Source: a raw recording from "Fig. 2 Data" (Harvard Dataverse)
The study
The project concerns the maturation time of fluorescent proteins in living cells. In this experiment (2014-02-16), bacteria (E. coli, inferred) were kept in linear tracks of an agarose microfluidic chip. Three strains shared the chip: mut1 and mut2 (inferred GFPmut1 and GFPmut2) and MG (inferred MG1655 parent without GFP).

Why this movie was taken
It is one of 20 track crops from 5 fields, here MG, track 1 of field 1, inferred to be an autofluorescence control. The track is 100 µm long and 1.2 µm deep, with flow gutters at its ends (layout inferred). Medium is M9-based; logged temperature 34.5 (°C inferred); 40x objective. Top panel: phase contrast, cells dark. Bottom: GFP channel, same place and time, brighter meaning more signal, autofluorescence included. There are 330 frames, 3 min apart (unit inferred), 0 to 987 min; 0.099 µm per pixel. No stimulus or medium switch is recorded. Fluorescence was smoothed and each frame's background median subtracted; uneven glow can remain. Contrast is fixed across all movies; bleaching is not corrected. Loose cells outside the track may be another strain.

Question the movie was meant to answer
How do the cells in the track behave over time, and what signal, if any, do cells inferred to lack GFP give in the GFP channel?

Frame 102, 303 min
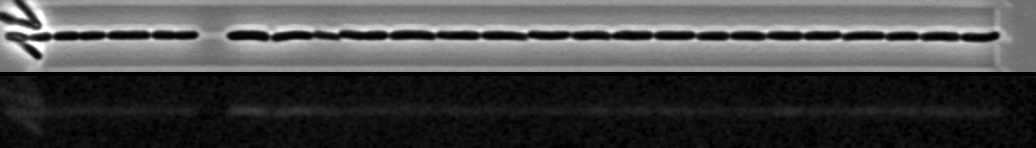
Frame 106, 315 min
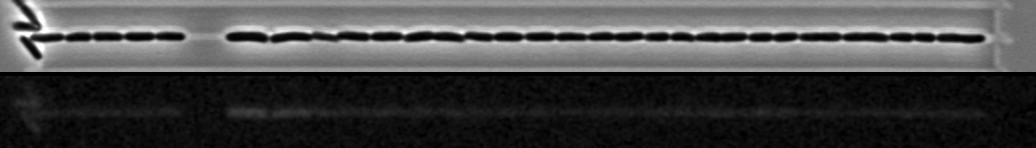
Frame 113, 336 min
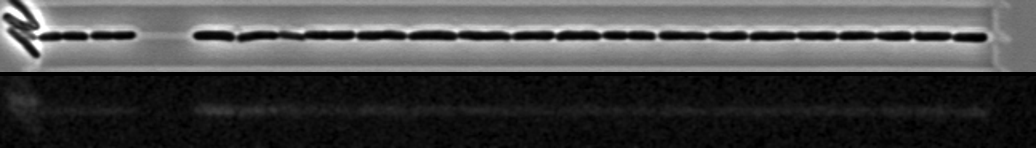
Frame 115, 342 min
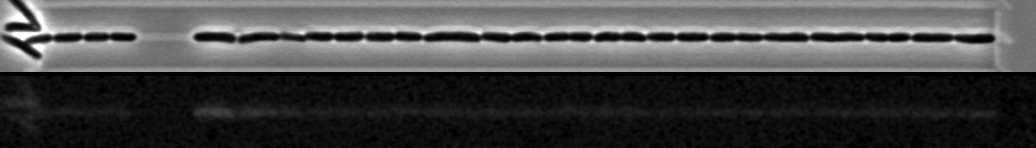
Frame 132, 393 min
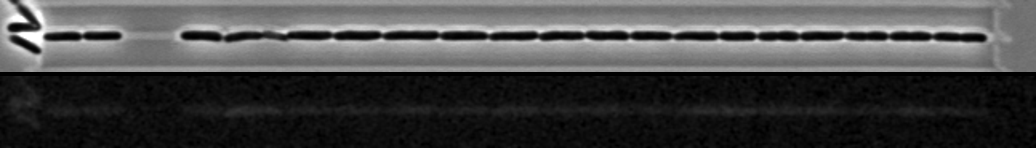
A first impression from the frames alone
Native glow of an arrested cell switches off and on twice while its outline stays the same. Seen in frames and measured in the notes: the thick cell glows at nearly twice the row until 267 min. It falls with its bent neighbour to less than half the row's signal by 279 min and recovers by 288 min. It stands out at 303-342 min, loses its excess again between 351 and 360 min while the neighbour stays near twice the row (366 and 393 min), and returns at about 402 min (both bright at 423 min). Established knowledge: flavins such as FAD fluoresce when oxidised and not when reduced (PMC6092379, cited in the notes). Inference: dye leakage or bleaching should not reverse, so a non-growing cell may be moving between redox or metabolic states, first in step with its kin and then alone. If so, an autofluorescence control would contain a label-free metabolic readout of arrested cells.

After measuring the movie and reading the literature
A dying bacterium's natural glow switches off twice
In one movie, one non-growing bacterium without an added fluorescent protein lost most of its faint natural green glow twice and regained it both times, the first time together with one related cell and the second time alone, just as it suddenly lengthened by about 7%.

The cause is untested: there is one channel and no redox, pH, voltage or permeability measurement. Repetition in other arrested cells could not be tested either.

Two related E. coli cells, a thick one (T) and a bent one (B), stop growing in a row of dividing neighbours and later fade into ghosts. Phase images show T separating from the mother of B and S (a short rod) at about 225-230 min. None should carry GFP, so the light is taken to be native.

The on-off glow is real: three reversible dips in two cells of one track. T fell from 10 counts to 3.0 at 279 min, against a row of 6, and was back at 9.5 by 288 min. B, not bright beforehand, fell with it from 5.3 to 2.0; S and the left neighbour did not dip. Both then brightened to 10-14. After 351 min T alone dropped from 13.4 to 4.7 in three frames, stayed near 4, and jumped from 4.1 to 8.2 between 399 and 402 min, while B stayed near 9. Width-integrated light falls too, background is flat and no frames repeat. A blind tracked scan flagged 11 of 3,939 windows here, ten of them this first dip, and none of 4,305 in two other MG movies. It cannot segment T beside the empty gap, so the second dip rests on the hand-checked trace.

'Outline stays the same' fails for the second dip. In the same 3-min step T lengthened by its largest jump, 0.29 µm or 7% on average, and its phase halo dropped for good; it then shrank below its old length. This looks like an envelope or osmotic failure (inference), and is too small to dilute the glow by two thirds. Against a simple story, B's larger halo step came with only a partial, lasting dimming, and T's length did not change in the first dip. The two dips may differ in cause.

My reading is a shared reversible change of fluorophore state, then a death step with some permanent loss and a further reversible dark period. Both cells end near 8.8, which fits a retained pool. Flavins are the best candidate (PMC6092379), but pH, ionic or binding effects could do the same.

The other MG movies hold no comparable arrested cells. The record does not mention this, and the paper could not be opened. PMC6092379 reports the rise of green glow in drug-treated cells; what is left as new is its repeated, reversible loss in a single dying cell. Flavin and NAD(P)H channels with voltage and permeability dyes, on many arrested cells, would settle it.

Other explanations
1. Cell tilt or z-shift in the 1.2 µm deep track. For: T's phase edge sharpness and halo fell at the second dip (edge-glow correlation 0.72), and row width rose slightly (0.13 px). Against: width-integrated light falls two- to four-fold, the phase change stays after the glow returns, and neighbours are constant. About 0.05.

2. Leakage and dilution only. For: lengthening and halo loss coincide with dip 2; B shows a partial drop with its own halo step. Against: the dips reverse. A likely contributor to the permanent part; as sole cause about 0.03.

3. Non-redox quenching of the same fluorophores (pH, ions, protein binding). Fits reversibility and the swelling; cannot be separated from redox here. About 0.33.

4. Fluorophore loss, then resynthesis or uptake. Against: 3-min recovery in a shrinking, non-growing cell. About 0.08.

5. Mechanical squeeze. For: dip 1 coincides with B bending at f91 and fast displacement. Against: glow recovers while the group still moves; dip 2 begins and ends without a jump. Possible trigger of dip 1; about 0.1.

6. Mistaken identity. Rejected by boundary tracking and automatic links in dip 1.

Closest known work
NEAREST: PMC6092379 (opened in passages). E. coli green autofluorescence rises under bactericidal treatment and is attributed largely to flavins; FAD glows when oxidised and not when reduced, and the authors say a higher oxidised/reduced ratio could raise the signal. Same: bright stressed cells, same colour, same candidate molecule. Left as new: repeated reversible loss and return in a single undrugged, arrested cell, and a loss starting with a lengthening step; I saw neither in the passages read.

PMC5795003 (opened in passages): single-cell NAD(P)H autofluorescence of E. coli rises and falls through the division cycle. Different: UV-excited, flavins largely filtered out, growing cells, gradual cycles.

PMC10105761 (opened in passages): minute-scale pyruvate and NAD(P)H fluctuations in single E. coli after glucose. Different: no flavin channel or death in the passages read.

PMC9231254 (opened in passages): flavin autofluorescence as a viability and metabolism readout in Cupriavidus by flow cytometry; no single-cell time course in the passages read.

PMC8406135 (abstract only): heterogeneous loss of proton motive force in E. coli under protonophores; not autofluorescence.

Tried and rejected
- First automatic tracking lost the group at its 26 px jump (f108-109) and gave false T/B traces after it; corrected in a check.
- The first dip scan crashed. The repaired, untracked scan gave short low runs in the other MG movies too (f111-113 in one, f43-45 in the other, 0.53-0.62); with cells tracked, none was a reversible dip.
- The tracked scan misses dip 2, because T then borders the empty gap and is not segmented; dip 2 rests on the hand-checked trace.
- One weak flagged window elsewhere (f320) was not followed up.
- Defocus, background shift, duplicated frames and identity swap were tested and rejected.
- 'Discrete levels', written in my first draft, is withdrawn: dip 1 falls and recovers over 3-4 frames, and floors and plateaus differ.
- B's length was too noisy to use.
- GFP-strain movies were uninformative.
- Data were smoothed (0.8 native px), background-subtracted and contrast-scaled; no projection over depth or averaging over time is recorded. The smoothing is far smaller than a cell, and one common subtraction per frame cannot darken one cell beside steady neighbours. Raw counts were not available.

